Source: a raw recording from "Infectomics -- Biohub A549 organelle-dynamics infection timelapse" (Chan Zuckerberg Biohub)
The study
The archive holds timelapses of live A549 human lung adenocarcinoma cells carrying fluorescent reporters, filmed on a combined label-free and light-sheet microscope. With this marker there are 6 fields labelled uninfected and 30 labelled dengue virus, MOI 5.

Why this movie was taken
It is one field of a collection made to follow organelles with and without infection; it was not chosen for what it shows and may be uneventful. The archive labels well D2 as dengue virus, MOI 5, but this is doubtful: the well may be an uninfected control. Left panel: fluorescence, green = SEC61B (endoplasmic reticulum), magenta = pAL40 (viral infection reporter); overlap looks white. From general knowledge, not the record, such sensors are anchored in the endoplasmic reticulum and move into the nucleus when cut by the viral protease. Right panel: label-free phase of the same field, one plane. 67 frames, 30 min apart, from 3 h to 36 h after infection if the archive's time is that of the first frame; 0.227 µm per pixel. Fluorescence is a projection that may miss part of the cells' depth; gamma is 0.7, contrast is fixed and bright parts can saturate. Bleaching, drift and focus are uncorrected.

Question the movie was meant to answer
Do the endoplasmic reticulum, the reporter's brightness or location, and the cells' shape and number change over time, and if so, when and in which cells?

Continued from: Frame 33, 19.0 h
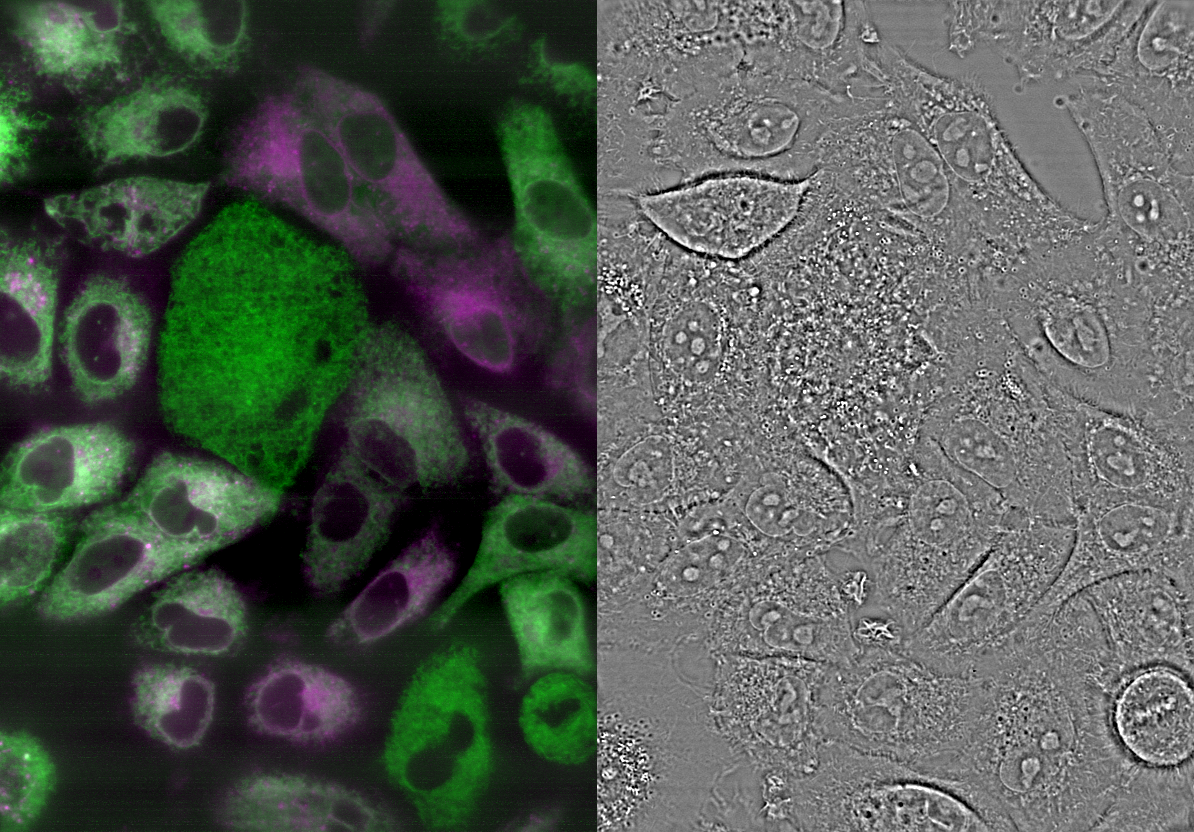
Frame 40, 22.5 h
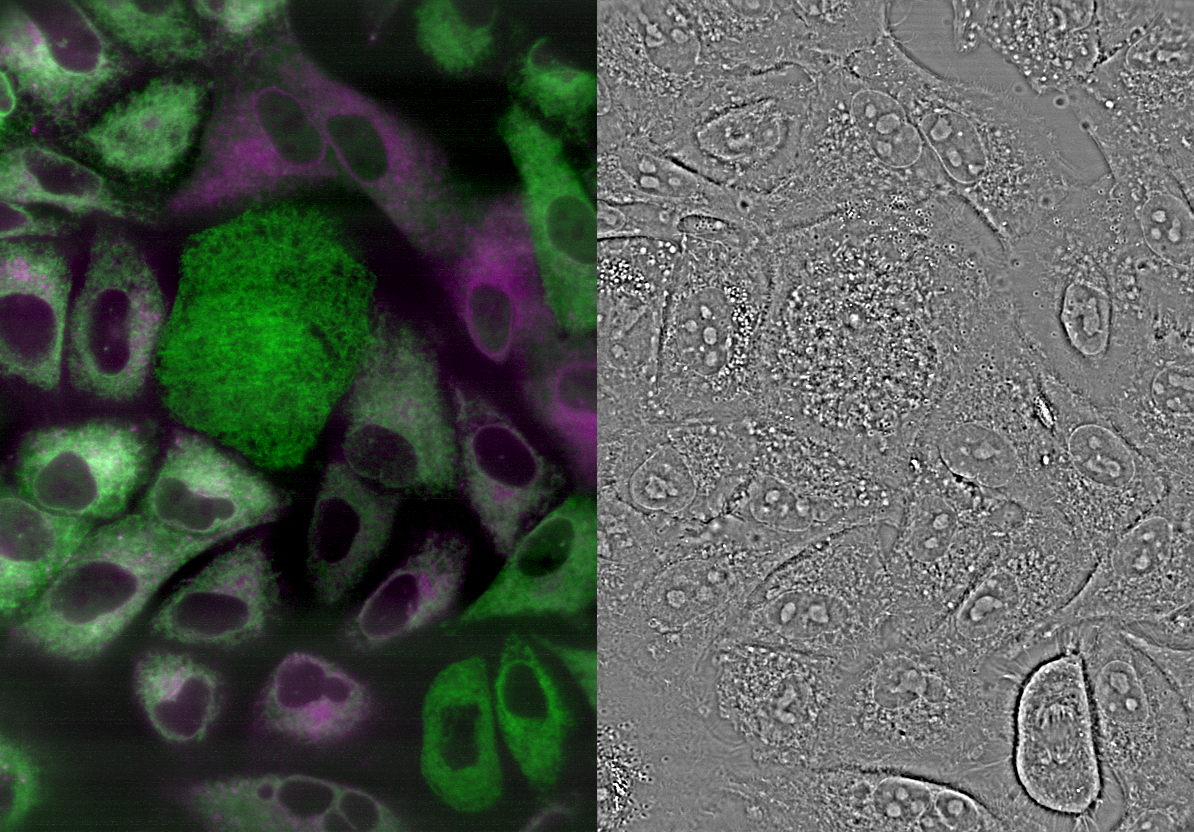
Division continues around the syncytium, and both mitotic candidates from 19.0 h are resolved. The triangular cell becomes two bodies by 19.5 h and two daughters with ER-outlined nuclei by 20.0 h, so its contraction was mitosis rather than stress. The metaphase ball gives two narrow, spreading daughters over the same hour. At the upper right edge, two smooth bodies on retraction fibres appear at 21.0 h and respread by 21.5 h, probably another division, partly out of view. Beside the new lower-right daughters, a SEC61B-rich cell whose nucleus looked two-lobed until 21.5 h opens it into one broad oval by 22.0 h and contracts abruptly by 22.5 h. Two transverse bands in phase lie within an elongated ER-free zone, as expected for anaphase chromosomes in a spindle that excludes ER. A long-standing constriction, from nuclear shape or overlying ER, therefore did not prevent mitotic entry.

The syncytium pulls in its lower tail, mostly between 20.0 and 21.0 h, becoming a compact polygon. Its ER pockets close and granules fill its centre in phase, but it keeps a fine peripheral mesh and does not round, so thickening still explains the veiled nuclei.

The daughter below and to the left of the syncytium stays lobed, while its neighbour's nucleus smooths. No interphase nucleus fills with pAL40, so cleavage remains unsupported.

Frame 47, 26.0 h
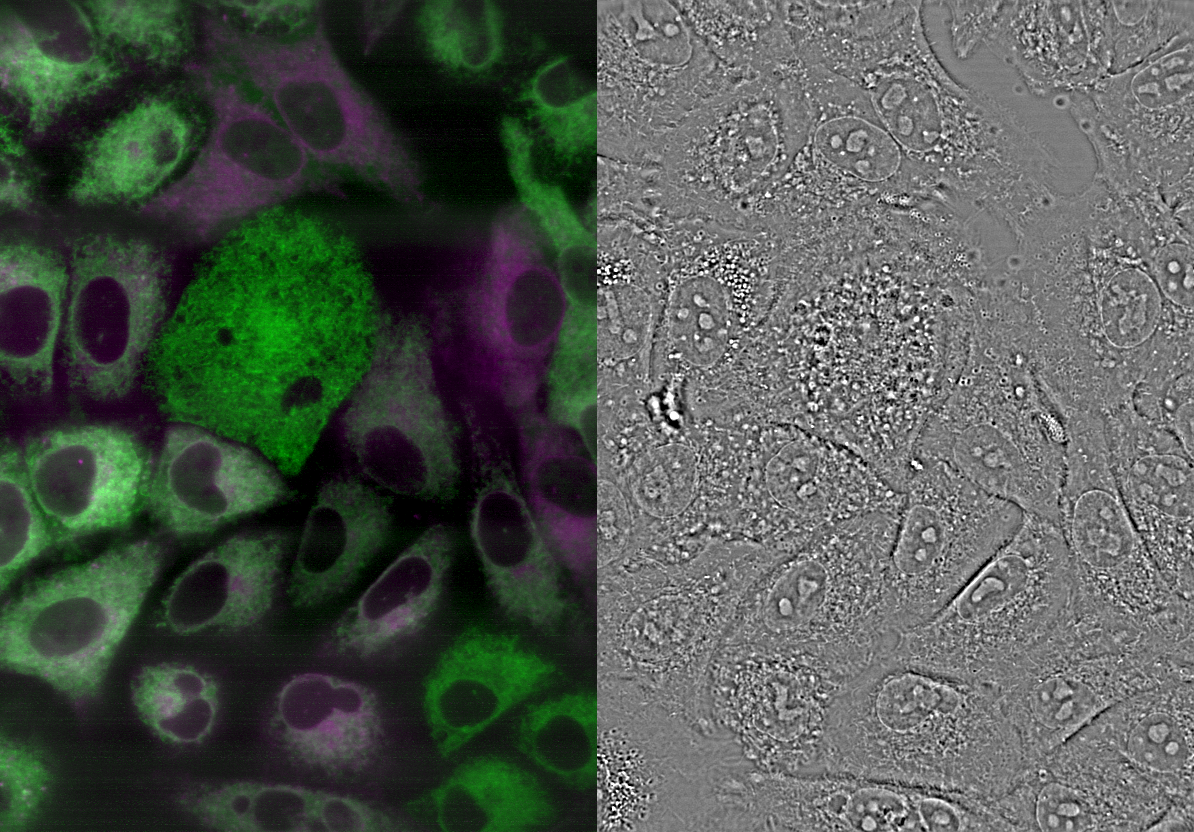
The SEC61B-rich cell in anaphase at 22.5 h finishes dividing quickly: by 23.0 h it is two separated daughters with ER-outlined nuclei, which then flatten beside their neighbour. Its earlier constricted nucleus, which had opened before it rounded, did not block division. No other cell clearly rounds.

The syncytium reopens ER-free spaces. A pocket on its right appears by 23.0 h, widens into an irregular gap by 24.0 h and condenses to a rounder one by 26.0 h, while a small hole on the left, present by 24.0 h, persists and matches a dark vesicle in phase. Its outline hardly changes, so these spaces open without spreading. Such reshaping again fits vacuoles, which probably swell and fuse.

Left of the syncytium, the lobed nucleus bends into a kidney shape around juxtanuclear ER. One daughter of the lowest pair shows a nucleus newly parted into lobes between 25.5 and 26.0 h, from deeper folding or a turned nucleus. The pAL40-rich cell to the right flattens, broadening its nucleus. A punctum over one nucleus is too local to be cleaved reporter, and no nucleus fills with pAL40.

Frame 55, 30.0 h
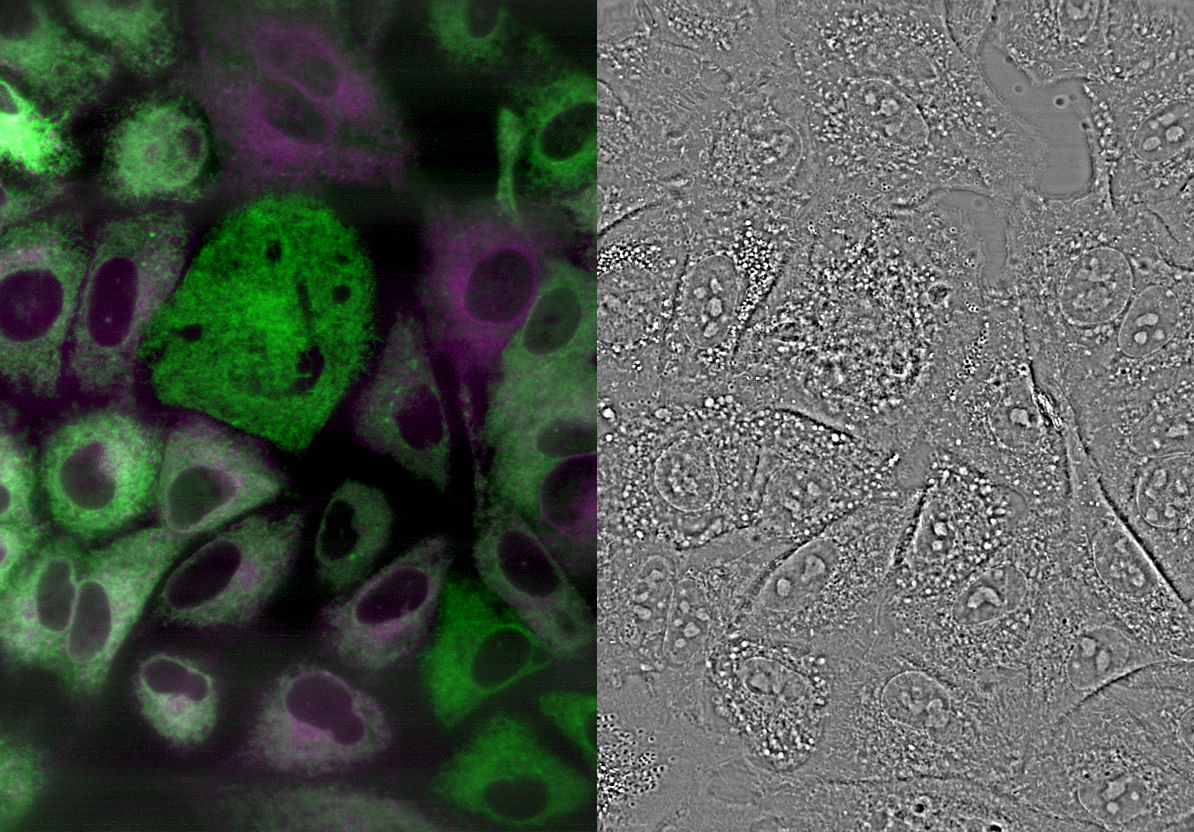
The syncytium is forming more ER-free spaces, so the vacuole-like remodelling seen since about 23 h is spreading through its cytoplasm. A hole opens at the left margin by 28.5 h, round holes become clear near the top and right by 29.5 h, and a narrow upper slit lengthens by 30.0 h. SEC61B puncta flare in the centre at 27.5 to 28.0 h and disappear. Swelling or fusing vacuoles would fit, but parting ER sheets could make the slit; neither identifies viral replication sites.

The cell below and to the left divides fast: rounded at 26.5 h around an ER-free bar, probably a metaphase plate, it is two daughters by 27.0 h, later flattened side by side.

The kidney-shaped nucleus fills out to an oval, so even its long-lived deformity was reversible, while its left neighbour's nucleus becomes indented as that cell compacts. The small cell below the syncytium also shrinks and fills with granules in phase, possibly from stress. At the upper left edge a cell with very dense ER moves further into view by 30.0 h; because it is arriving, its brightness is not evidence of ER expansion. No interphase nucleus clearly fills with pAL40.

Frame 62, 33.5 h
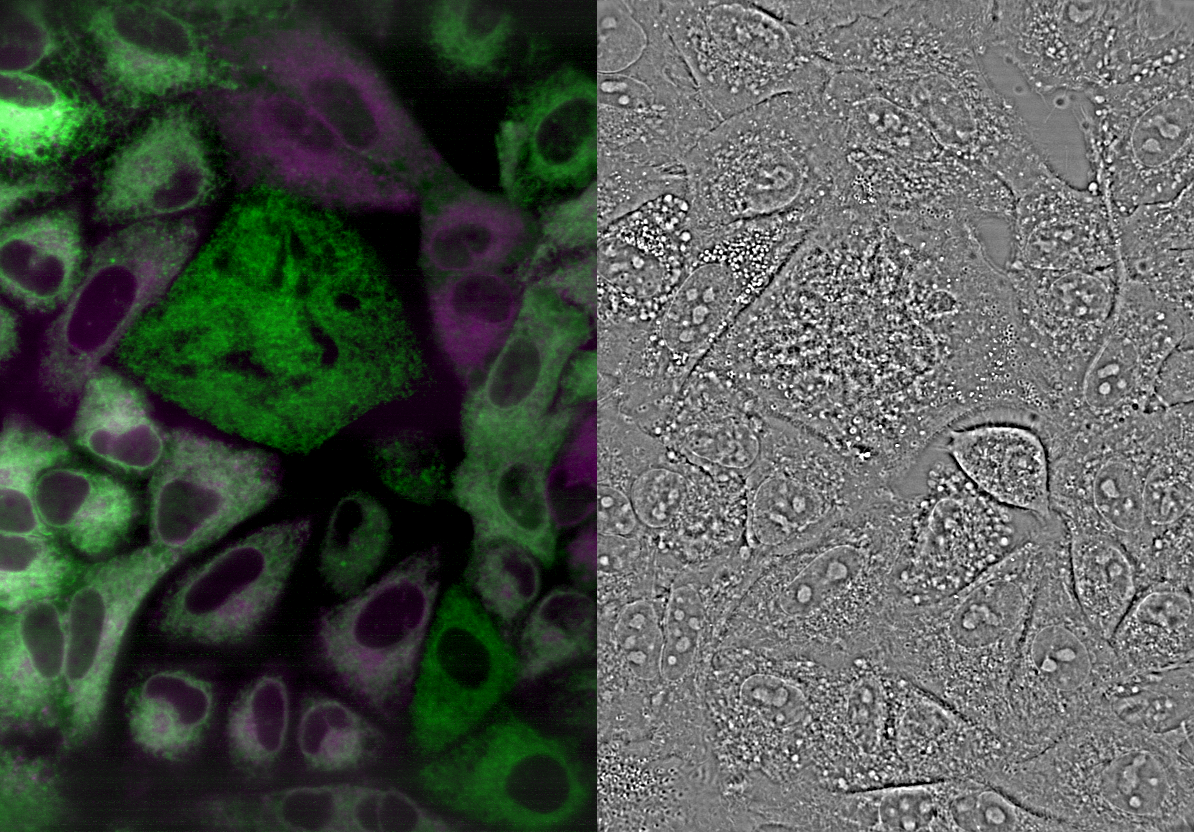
A second burst of division runs through the syncytium's neighbours, so the population still cycles past 30 h. The left-edge cell loses its nuclear outline by 30.5 h and is a ball at 31.0 h, with a daughter respread by 32.0 h. The round cell below and to the left, and another at the lower right, become pairs by 32.0 h, when a pAL40-rich cell at the right edge also rounds. The pAL40-rich cell on the right, its nucleus crossed by an ER fold at 32.0 h, and the lobed-nucleus cell of the lowest pair are both in metaphase at 32.5 h and paired by 33.0 h. In these last daughters pAL40 is again excluded from the re-formed nuclei, so cleavage remains unsupported.

The syncytium does not round but becomes a polygon by 32.0 h and keeps spreading, its area growing by roughly a sixth between 30.0 and 33.5 h. Its round holes give way to elongated clefts, radiating near the top and branching at the lower left, so parting or folding ER as the cell flattens now explains many of them better than swelling vacuoles.

The cell to its lower right contracts by 31.5 h and stays compact without a furrow, its SEC61B dim and punctate: probably stress or early death, though stalled mitosis is possible.

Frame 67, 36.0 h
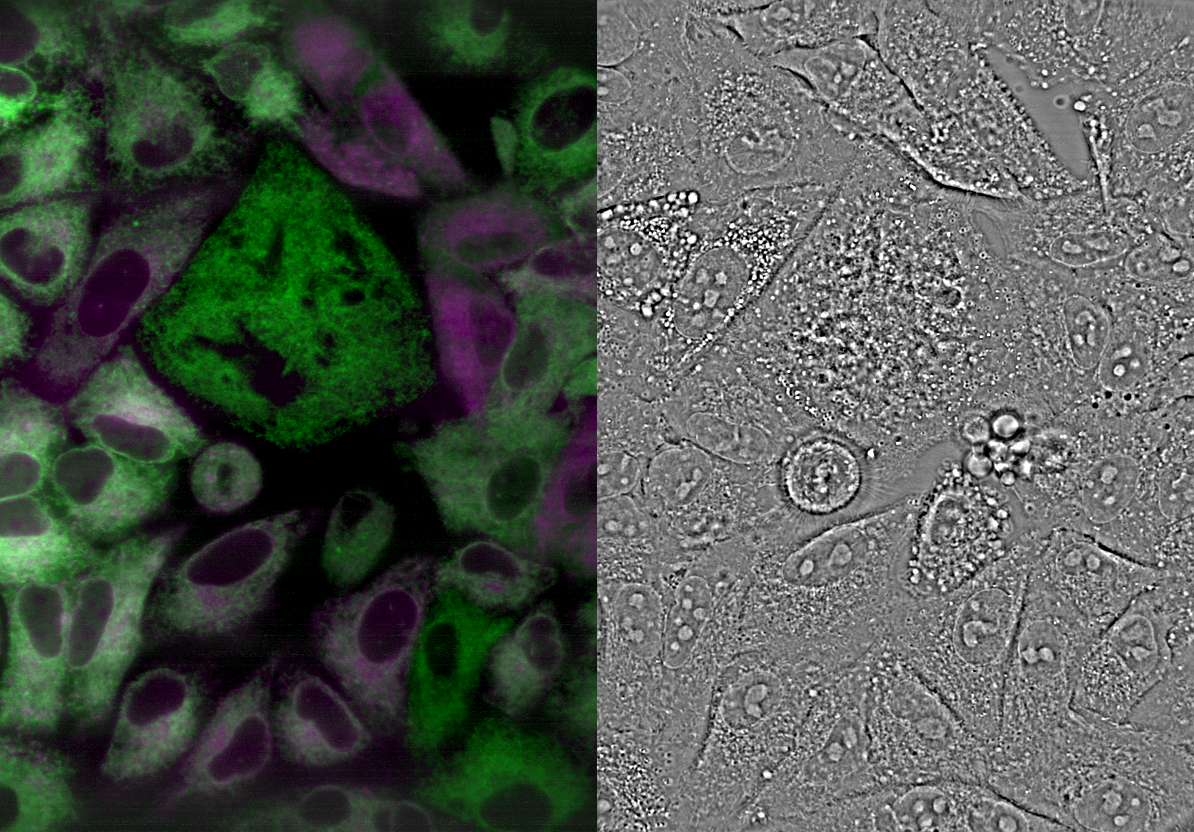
The compact cell to the syncytium's lower right is dying, as suspected: it shrinks at 34.0 h, then breaks into a blebbed cluster by 34.5 h and loses most SEC61B signal. It shows no respreading through 36.0 h, so apoptosis-like death fits better than stalled mitosis, but nothing ties it to dengue.

Other neighbours keep cycling. An upper-edge cell rounds at 34.0 h, splits by 34.5 h and respreads. The pAL40-rich cell above the syncytium contracts at 34.5 h and probably divides. The cell below and to the left contracts from 35.5 h into a ball around a small ER-free centre, consistent with early mitosis.

The syncytium extends its upper corner as that neighbour withdraws, and keeps spreading. Its lower clefts join into a broad, irregular ER-free space without an envelope rim, so parted ER or merged vacuoles fit better than a nucleus. The round right-hand hole matches a vesicle in phase.

Measurable nuclei hold about 0.6 of the cytoplasm's pAL40 and none exceeds it clearly, the same as in an uninfected control; in two dengue-labelled wells of this experiment about three quarters of measured nuclei are brighter than their cytoplasm by now, typically five- to sixfold. Weak contrast in some pAL40-rich cells fits overlap or recent division. This field therefore shows no protease activity at 36 h.

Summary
SEC61B marks an ER continuous with the nuclear envelope, the membrane dengue would use for replication; pAL40 would enter the nucleus if viral protease cut it. Over 33 h, A549 cells mainly crawl, divide and crowd into a near-continuous layer. At 3.0 to 3.5 h the ER of two SEC61B-rich central cells becomes continuous, leaving one apparent syncytium with about five nuclei and almost no pAL40. It spreads until about 8 h, compacts to roughly half that area by 16 h, holds until 30 h and then respreads by about a third by 36 h. Its ER moves over nuclei, opens and closes around vacuole-like spaces, and ends with irregular clefts, but the cell never visibly rounds for mitosis.

Its neighbours divide repeatedly from about 4 h, notably at 10.5 to 13.5 h and 30.5 to 33 h. Their ER is excluded from the spindle region (bar at 19.0 h), then encloses daughter nuclei within about an hour. Lobed nuclei often smooth later. One compact cell fragments by 34.5 h, probably by apoptosis. pAL40 stays mainly cytoplasmic throughout.

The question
The movie answers largely in the negative for infection. ER changes clearly, but mostly with mitosis (10.5, 19.0 and 22.5 h), spreading and the syncytium's remodelling (6.5, 19.0 and 36.0 h); none is specific to infection. pAL40 shows no lasting nuclear fill: its spread through the right-edge cell at 10.5 h reversed by 11.0 h, and measurable nuclei stay near 0.6 of cytoplasmic brightness from start to end, as in an uninfected control field. In two other dengue-labelled wells of the same row, most measured nuclei outshine their cytoplasm from 12 to 18 h onward. A comparable ER-anchored reporter begins to move at about 8 h after dengue infection (PMC9640912). Both markers dim, SEC61B by about half before 12 h; the control dims too, so bleaching or dilution is likelier than a viral effect. Cell profiles roughly double between 3.0 and 36.0 h, through division and immigration, with one probable death. The field thus behaves like an uninfected well. A row C well labelled dengue also shows almost no nuclear reporter, so failed or blocked infection remains possible.

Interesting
1. The multinucleate cell persists without visible mitosis while its neighbours cycle. It may have left the cycle, perhaps through polyploid arrest. Persistence is clear; its origin by fusion is uncertain because overlap, or an ER seam within one cell, could mimic it. Membrane labelling with 3D imaging would test fusion, and a FUCCI reporter or EdU would test cycling.

2. ER folds cross the nuclei of several cells within an hour before they round or contract (4.0, 9.5, 18.0 and 32.0 h), and several daughters form ring-like or lobed nuclei that smooth over hours. Envelopes may fold at mitotic entry and close around trapped ER at exit. I am moderately confident; lamin, histone and SEC61B imaging in 3D would separate envelope folding and trapped membrane from chromosome errors.

3. pAL40 puncta fall about sevenfold, from roughly 330 in the field at 3.0 h (peaking near 9 h) to about 50 at 36.0 h, while the cell-covered area grows. The uninfected control loses its puncta too, so the cause is not dengue. Cells may clear aggregates or lysosomal reporter, but bleaching also pushes dim spots below detection: by a relative measure the fall is smaller. LAMP1 co-imaging, lysosomal inhibition and a bleaching control would test this.

